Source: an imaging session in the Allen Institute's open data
# Inhibition in visual cortex keeps step with a stop-and-go mouse

This mouse was supposed to watch a series of pictures and lick when the picture changed. It worked in sprints, running for a few seconds, braking hard, licking and running again, hundreds of times in an hour. The inhibitory neurons of its primary visual cortex went along. Eight or nine in ten became less active when it stopped, even though the pictures kept coming.

Beneath that common swing, the cells divided the work. Those driven by pictures were densest in the middle of the imaged column. They joined each run at once, but on a blank screen they dropped out within a few seconds. Others, densest near the surface, grew active when the screen was blank and joined a run slowly. The population also marked picture changes just as clearly when the mouse was scored as missing them. On most of those trials the mouse had in fact slammed to a halt.

## The cells and the task

Cortical inhibition comes from several families of interneurons. Other work has shown that parvalbumin (PV) cells inhibit the cell bodies of excitatory neurons, somatostatin (SST) cells inhibit their dendrites, and cells containing vasoactive intestinal peptide (VIP) mainly inhibit SST cells. Layer 1 has further types of its own. In this adult male mouse, the calcium indicator jGCaMP8s was targeted to all inhibitory neurons. The families were therefore recorded together but cannot be told apart, and every family name attached to a result below is a guess.

The recording, from the Allen Institute, holds 443 usable interneurons in a column 400 µm wide. They lay in eight planes, each imaged about 11 times a second, from 44 to 294 µm deep. That nominally spans layers 1 and 2/3. Activity is given in SD, the standard deviation of each cell's own signal during the task.

One of eight natural pictures appeared for 0.25 s every 0.75 s and repeated until another replaced it. A lick within about 0.75 s of a change earned water, and an early lick restarted the trial. On 160 occasions a picture was left out. Five minutes of grey screen came before and after the task, and ten showings of a 30 s film ended the session. The protocol introduces a new picture set at this stage, although the session alone cannot confirm that this was the mouse's first sight of it.

The mouse was impulsive. It began 935 bouts of licking, typically 3.5 s apart, and aborted 826 of 977 trials. It licked in time for 61 of 127 changes (48%) and for 8 of 19 sham changes (42%). That looks like guessing, but the shams were few, and it licked for only about 30% of several hundred comparable repeats.

## Almost every interneuron falls when the mouse stops

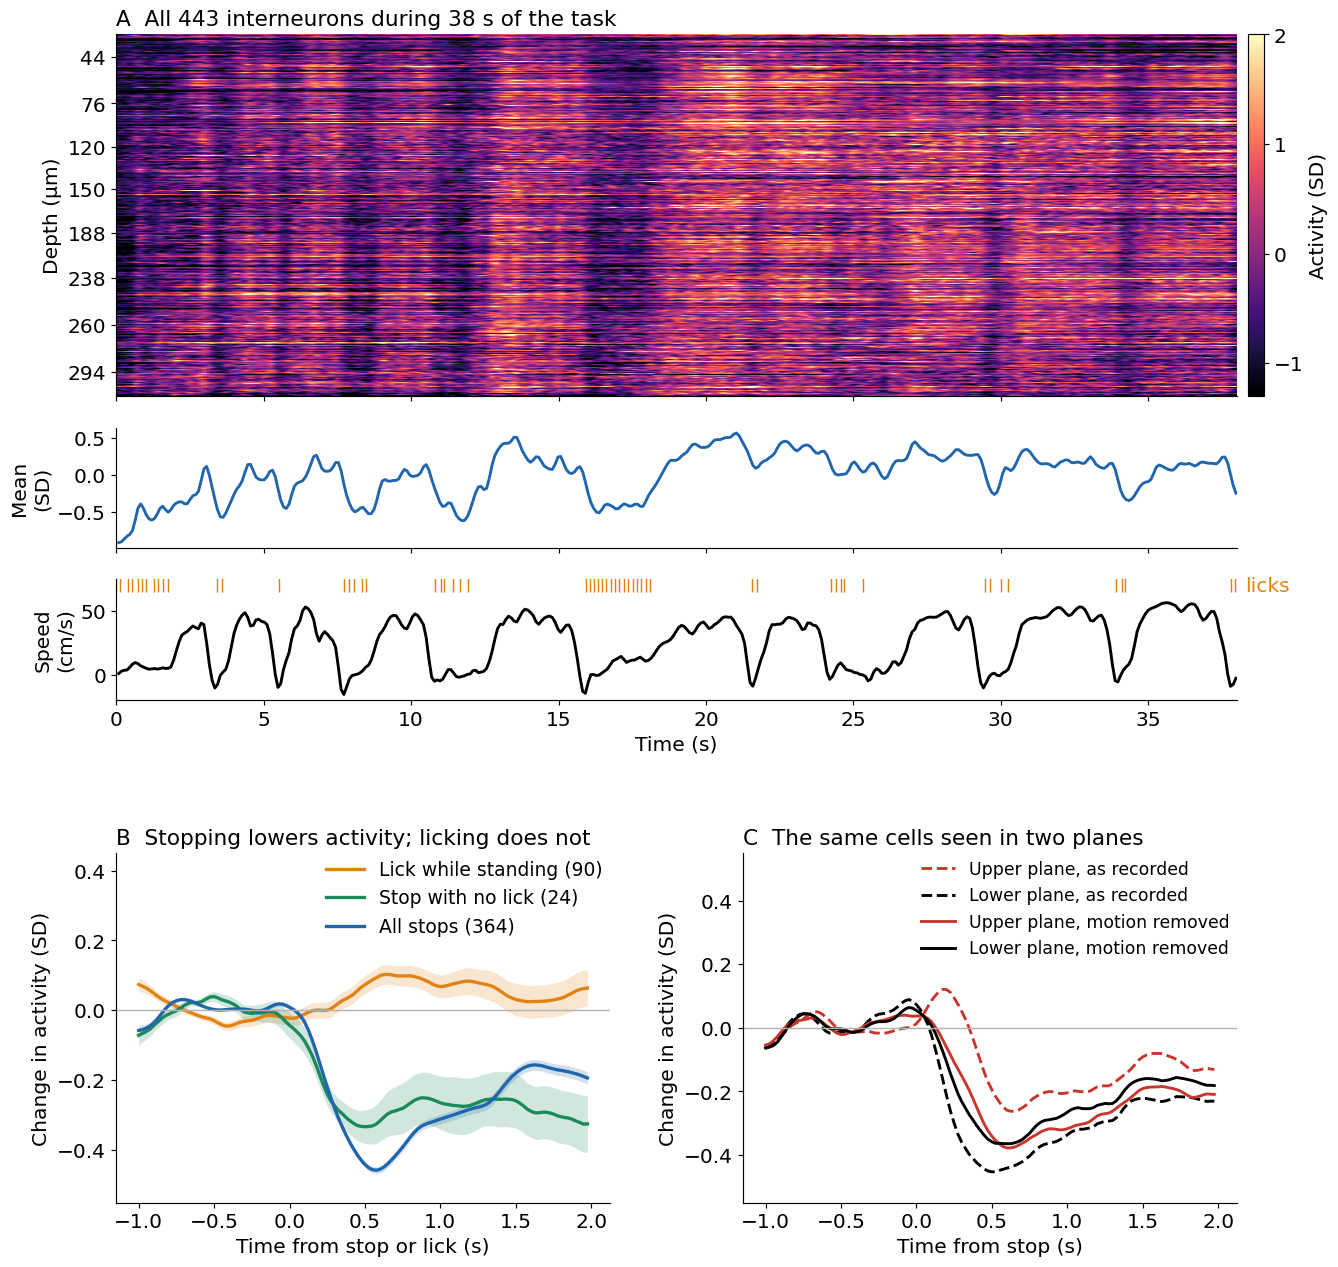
The dark vertical bands in panel A are stops. Across 364 sharp stops that fell clear of changes and omissions, 409 of the 443 cells (92%) reliably lost activity and only 8 gained it. The surrounding mesh of inhibitory fibres dimmed too, and with its glow fully subtracted the share was 83%. The average cell fell by 0.38 SD, and the population fell on 359 of the 364 occasions (panel B; shading in all figures is the standard error). Its fall was half complete 0.26 s after the fall in speed. When the mouse set off again, 414 cells rose.

Running mattered far more to the summed activity than the screen did. In held-out stretches of the task, running alone accounted for 43% of the variance in the population average, beyond what anything else explained. The pictures accounted for 5%, and licks and rewards for less than 1% each. Single cells were more evenly divided, at a median of 12% for running and 7% for pictures. Picture preferences differ between cells and partly cancel in the sum, whereas running pushes nearly all cells the same way.

Licking was not the cause. The population fell by 0.30 SD at 24 stops that had no lick, and it did not fall when the mouse licked while already standing. Nor was the picture rhythm responsible. Three quarters of stops came within 0.3 s of a picture's onset, but the fall was nearly as large at other moments.

Running is known to raise the activity of PV, SST and VIP cells alike during visual stimulation (Pakan et al., 2016, eLife). Here that influence came and went within a fraction of a second, so each lick that followed a run was accompanied by a dip in inhibitory activity. The likely sources are acetylcholine and movement-related excitation, acting both directly and through local excitatory cells. Neither those cells nor the pupil were available, so movement cannot be separated from the arousal that comes with it. Less inhibitory activity also need not mean more excitatory firing, since both may fall together.

## Most cells that seem excited by braking are moving into focus

As recorded, 86 cells brightened briefly about 0.2 s after a stop. They looked like a distinct group signalling the brake, but most of the effect was mechanical.

Some cell bodies straddled two imaging planes. In 20 of 22 such pairs, the upper view brightened relative to the lower view at a stop (panel C above). A real burst of spikes would brighten both, so the tissue had evidently shifted upward. A cell's sensitivity to vertical jitter during steady running also predicted its early response to a stop, with a correlation of 0.84.

Removing this motion cut the disagreement between the two views by 85%. Some 30 to 40 cells still showed an early rise, which could be real or could be leftover motion. The population's fall hardly changed, from 0.39 to 0.38 SD, because the shift brightened some cells and dimmed others. The other calcium signals described here have the motion removed. During the task, this column held at most a small minority of interneurons that were excited by stopping.

## Picture-driven cells stay with a run when there is something to see

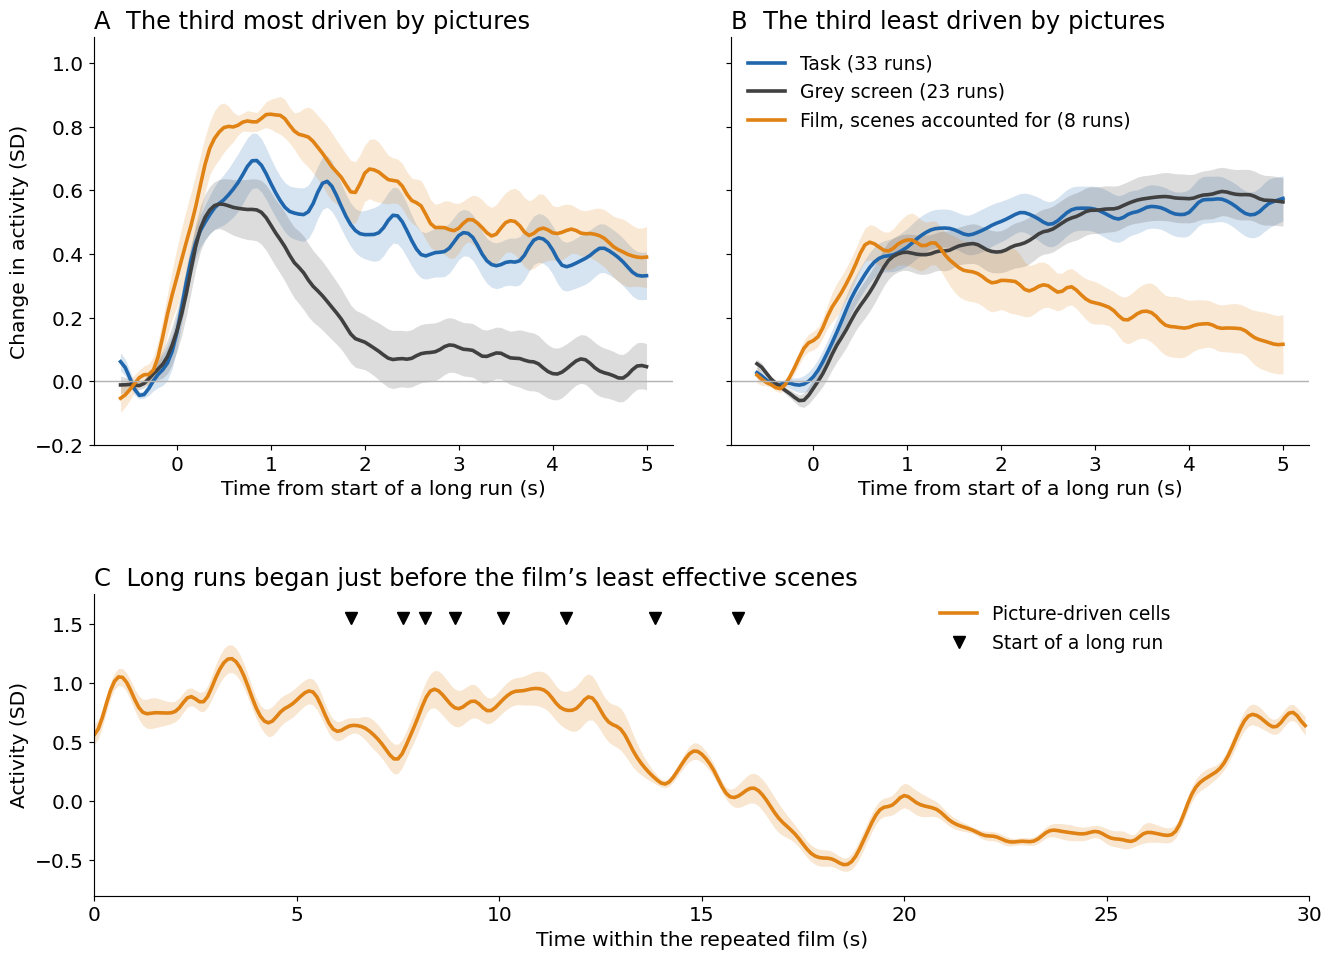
Two sets of cells that behaved alike during the task came apart on the grey screen. They are the third of cells that responded most to the pictures and the third that responded least, followed here through runs lasting at least five seconds.

The least picture-driven cells reported running steadily (panel B). On the grey screen they rose by 0.29 SD in the first second and stood at 0.58 SD in the fifth. During the task the values were almost the same, 0.33 and 0.55 SD.

The most picture-driven cells also jumped at the start of a run on the grey screen, by 0.54 SD (panel A). They then sank back to 0.04 SD by the fifth second, although the mouse was still running, and faster than in the task. The fading was complete by then before the task but slower after it, when 0.26 SD remained. During the task they went from 0.60 to 0.38 SD. Stops told the same story. These cells hardly fell at stops on the grey screen, but fell by 0.43 SD at task stops matched for speed and length of run.

The film sustained them too. Its scenes moved these cells by about 1 SD, and the mouse halted at the same point on nine of ten showings, setting off again shortly before the scenes that drove them least (panel C). With the scenes accounted for, they rose by 0.79 SD at the start of a run and still held 0.44 SD in the fifth second, much as in the task. Here it was the least picture-driven cells that faded, from 0.39 to 0.15 SD. Only eight long runs support this, but it suggests that visual input is enough to keep picture-driven cells with a run, without any task.

Other work has found that the effect of running depends on what is on the screen, most often in SST cells (Pakan et al., 2016; Dipoppa et al., 2018, Neuron). In this session the context changed how long the effect lasted and left its onset largely intact. One possible mechanism is that a brief excitation at the start of a run is overtaken by inhibition from the steadily active cells, unless sensory drive offsets it.

## Cells that fill the gaps lie above and below cells that follow the pictures

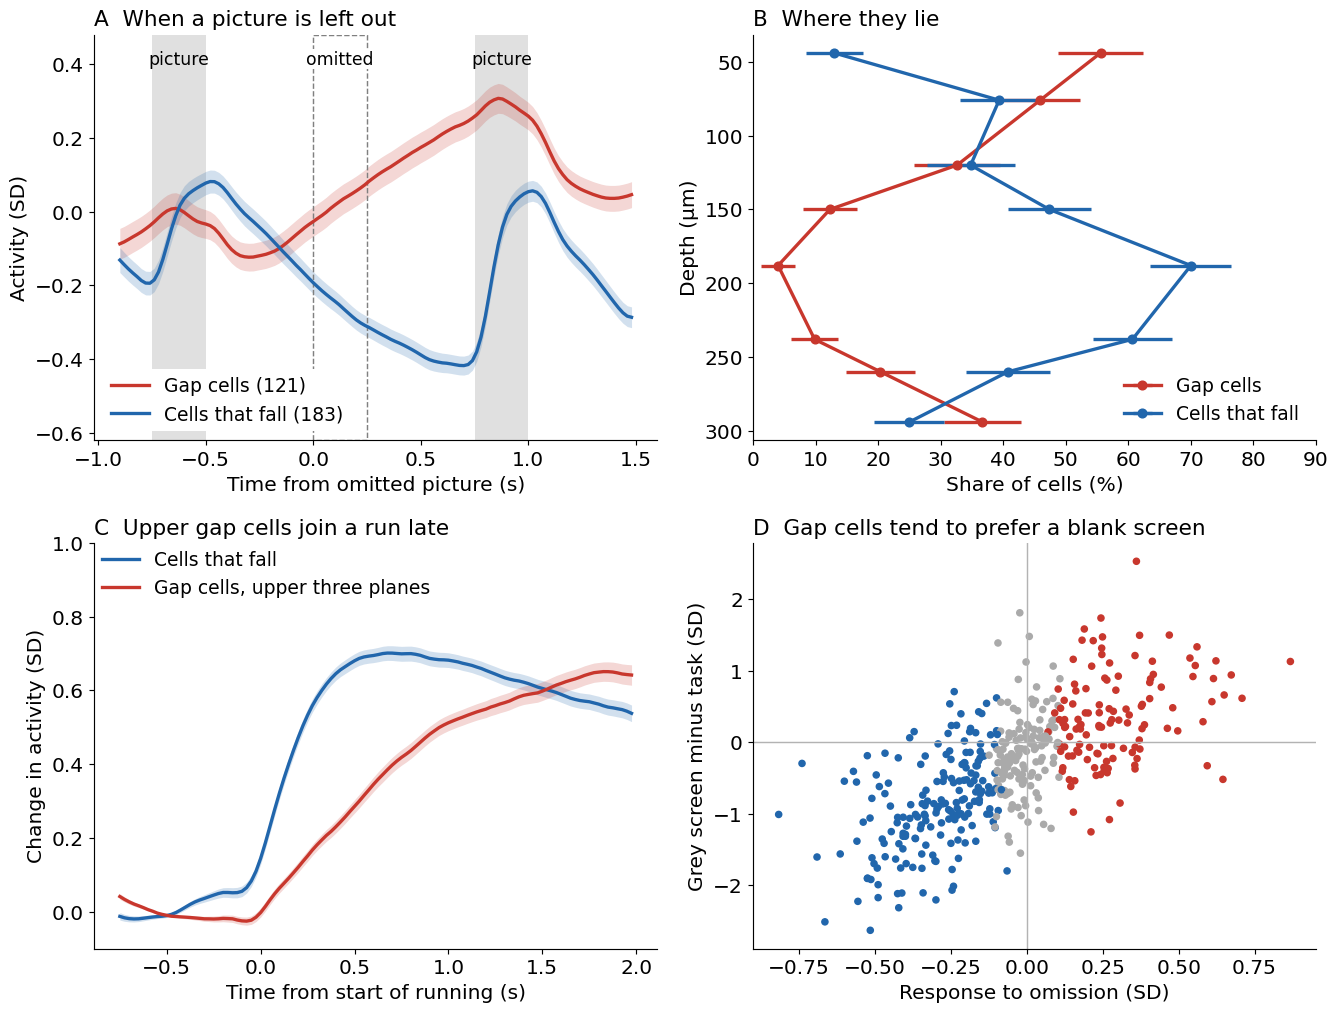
A repeated picture excited 329 cells (74%) and suppressed 44 (10%). Suppression was most common near the surface, affecting 23% of cells in the top two planes and 5% below them.

An omitted picture split the population. With running accounted for, 183 cells (41%) sank as their usual drive failed to arrive. Another 121 (27%), called gap cells here, climbed until the next picture came (panel A). They included 31 of the 44 suppressed cells, although about half of gap cells rose briefly at each picture before dipping. Each cell's response was stable, with a correlation of 0.91 across cells between the first and last 80 omissions. Responses formed a continuum, so the two labels name its ends.

The two ends were arranged in a sandwich (panel B). Gap cells made up 56% of interneurons at 44 µm and 46% at 76 µm. They dwindled to 4% at 188 µm, then unexpectedly returned, reaching 37% at 294 µm. The falling cells had the opposite profile and peaked at 70% at 188 µm. The deep gap cells were not a product of background subtraction, as all 39 of them also rose in their raw fluorescence.

The climb could be mistaken for surprise at a missing picture, but two observations argue against that. First, the upper gap cells began climbing about 0.3 s before the picture was due, and they did not climb any faster once it failed to appear. Second, a cell's omission response predicted how much it preferred five minutes of grey screen to the task, with running in both (correlation 0.69, panel D). Two thirds of gap cells were more active on the grey screen, against a tenth of the falling cells. The simplest reading is that pictures hold these cells down, perhaps through picture-driven interneurons, and a blank releases them. This agrees with evidence from passively viewing mice that such ramps reflect relaxation from the last stimulus (Huang et al., 2026, Science Advances). Expectation could still contribute, since a third of gap cells did not prefer the grey screen. Running also mattered: the upper gap cells climbed by 0.59 SD when the mouse ran through an omission and by only 0.16 SD when it stood.

VIP cells are obvious candidates, because they are suppressed by high contrast (Millman et al., 2020, eLife) and ramp during omissions. Yet in this task they are reported to ramp among familiar pictures and to do little during omissions of new ones (Garrett et al., 2020, eLife). Here, with running accounted for, the upper gap cells already climbed by 0.30 SD over the first 20 omissions, growing to 0.44 SD over the last 20. The growth could reflect increasing familiarity. The early climb may mean that these pictures were not wholly new to the circuit, or that many gap cells belong to other families, such as those of layer 1.

## Upper gap cells join a run late

Gap cells in the upper three planes were also slow to respond to movement (panel C above). After the mouse set off, they took a median of 0.56 s to reach half their rise. Other cells in the same planes took 0.22 s, and the deep gap cells were about as quick. The cells that fall during omissions took 0.13 s, the same as running speed itself. The order was the same for starts on the grey screen, so the picture rhythm did not create it.

Slow calcium handling probably exaggerates the difference. In estimates of the underlying firing, the upper gap cells lagged the falling cells by only about 0.12 s at half rise, though they still peaked much later, at 0.65 s against 0.20 s.

Each run therefore seems to begin with a pulse of inhibition from picture-driven cells, followed by a slower build-up near the surface. A plausible guess is that the first arrives through fast excitatory synapses, while the second depends on neuromodulation or has to wait for that first pulse of inhibition to ease.

## The circuit registers the changes that the mouse is scored as missing

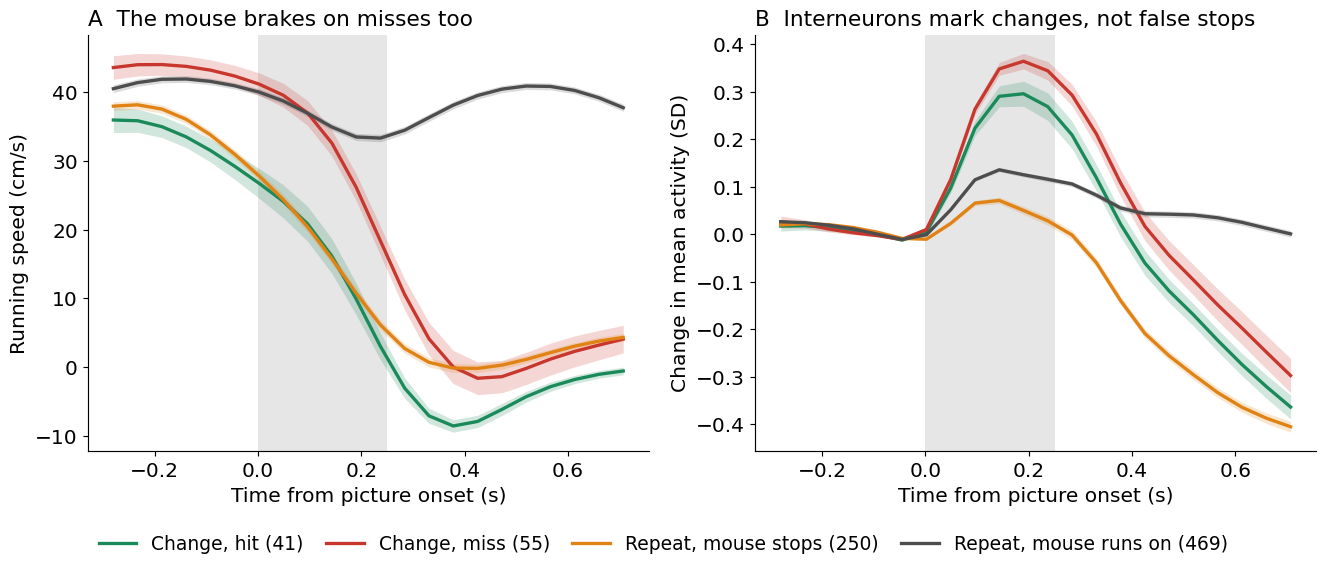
When the mouse was running, a changed picture raised the population by 0.31 SD, more than three times the 0.09 SD evoked by repeats of the same pictures. The extra response appeared in 326 cells (74%), spread over every depth, and only 4 cells responded less. It did not fade between the first and second half of the hour. Within 0.2 s of onset, the pattern of activity distinguished single held-out changes from repeats with a score of 0.97, where 0.5 is chance and 1 is perfect.

Misses evoked no less than hits: 0.33 SD against 0.27 SD (panel B). That small difference was unreliable once speed and picture were accounted for. The wheel suggests why misses were not weaker (panel A). The mouse came to a halt for 90 of the 100 changes that arrived while it was running, against 35% of comparable repeats. It halted on 45 of the 55 misses among them. In 38 of all 66 misses (58%) it licked within 1.5 s but outside the rewarded window, as it did after 36% of comparable unanswered repeats. It scored on 27% of changes met at more than 35 cm/s and on 66% of those met at lower speed. Many misses were thus probably failures to stop and lick in time.

The mouse's false stops seem to have had a different origin. When it halted for a repeated picture, the interneurons gave no change-like response, and their activity pattern looked no more like a change than when it ran on (score 0.46). The mouse had already shed about 10 cm/s before those pictures appeared, as it had before the average hit. It seems to have braked partly on a guess and partly on sight. When it was not already slowing, it still halted for 84% of changes and only 14% of repeats.

The change response probably arises because inputs adapt to the repeated picture and a different picture recruits rested ones. In keeping with this, the same picture returning after an omission evoked a large response, 0.25 SD, and halted the running mouse on 40 of 64 occasions. Whether these interneurons help trigger the halt is unknown.

## Depth matters more than sideways distance

Despite their common swing with running, the interneurons carried detailed visual information. Their joint activity identified which of the eight pictures was showing on 99% of held-out repeats, and on 98% when the mouse stood still.

Cells at 120 to 238 µm had the most similar preferences. Their activity levels across the eight pictures correlated at 0.24 on average, against 0.09 among the cells above and 0.06 among those below. In the brief rise after each flash, however, the deepest cells agreed nearly as well as the middle ones, and only the top two planes stood apart. Pooling from a common set of local excitatory neurons, as PV cells are thought to do, could produce such agreement.

Fluctuations left over after pictures, running and licking were accounted for also followed depth. Nearby cells in neighbouring planes correlated at 0.17. A sideways separation of 150 to 250 µm lowered this only to 0.15, while a similar vertical separation lowered it to 0.11. Function mattered within a depth too. Upper gap cells correlated at 0.24 with one another, but at 0.12 with the falling cells scattered among them. The population did not break into sharply bounded assemblies. Most of the correlation spanned the whole column, with a modest extra share among cells at similar depths, as expected if cell types and their long-range inputs are arranged by layer.

These results come from one column in one mouse, and the sandwich of gap cells in particular needs repeating. In other work, visual responses separated the major interneuron families, while modulation by brain state also differed among finer subtypes (Bugeon et al., 2022, Nature). Molecular identification of these cells could show whether the upper and deep gap cells are one kind of neuron or two.

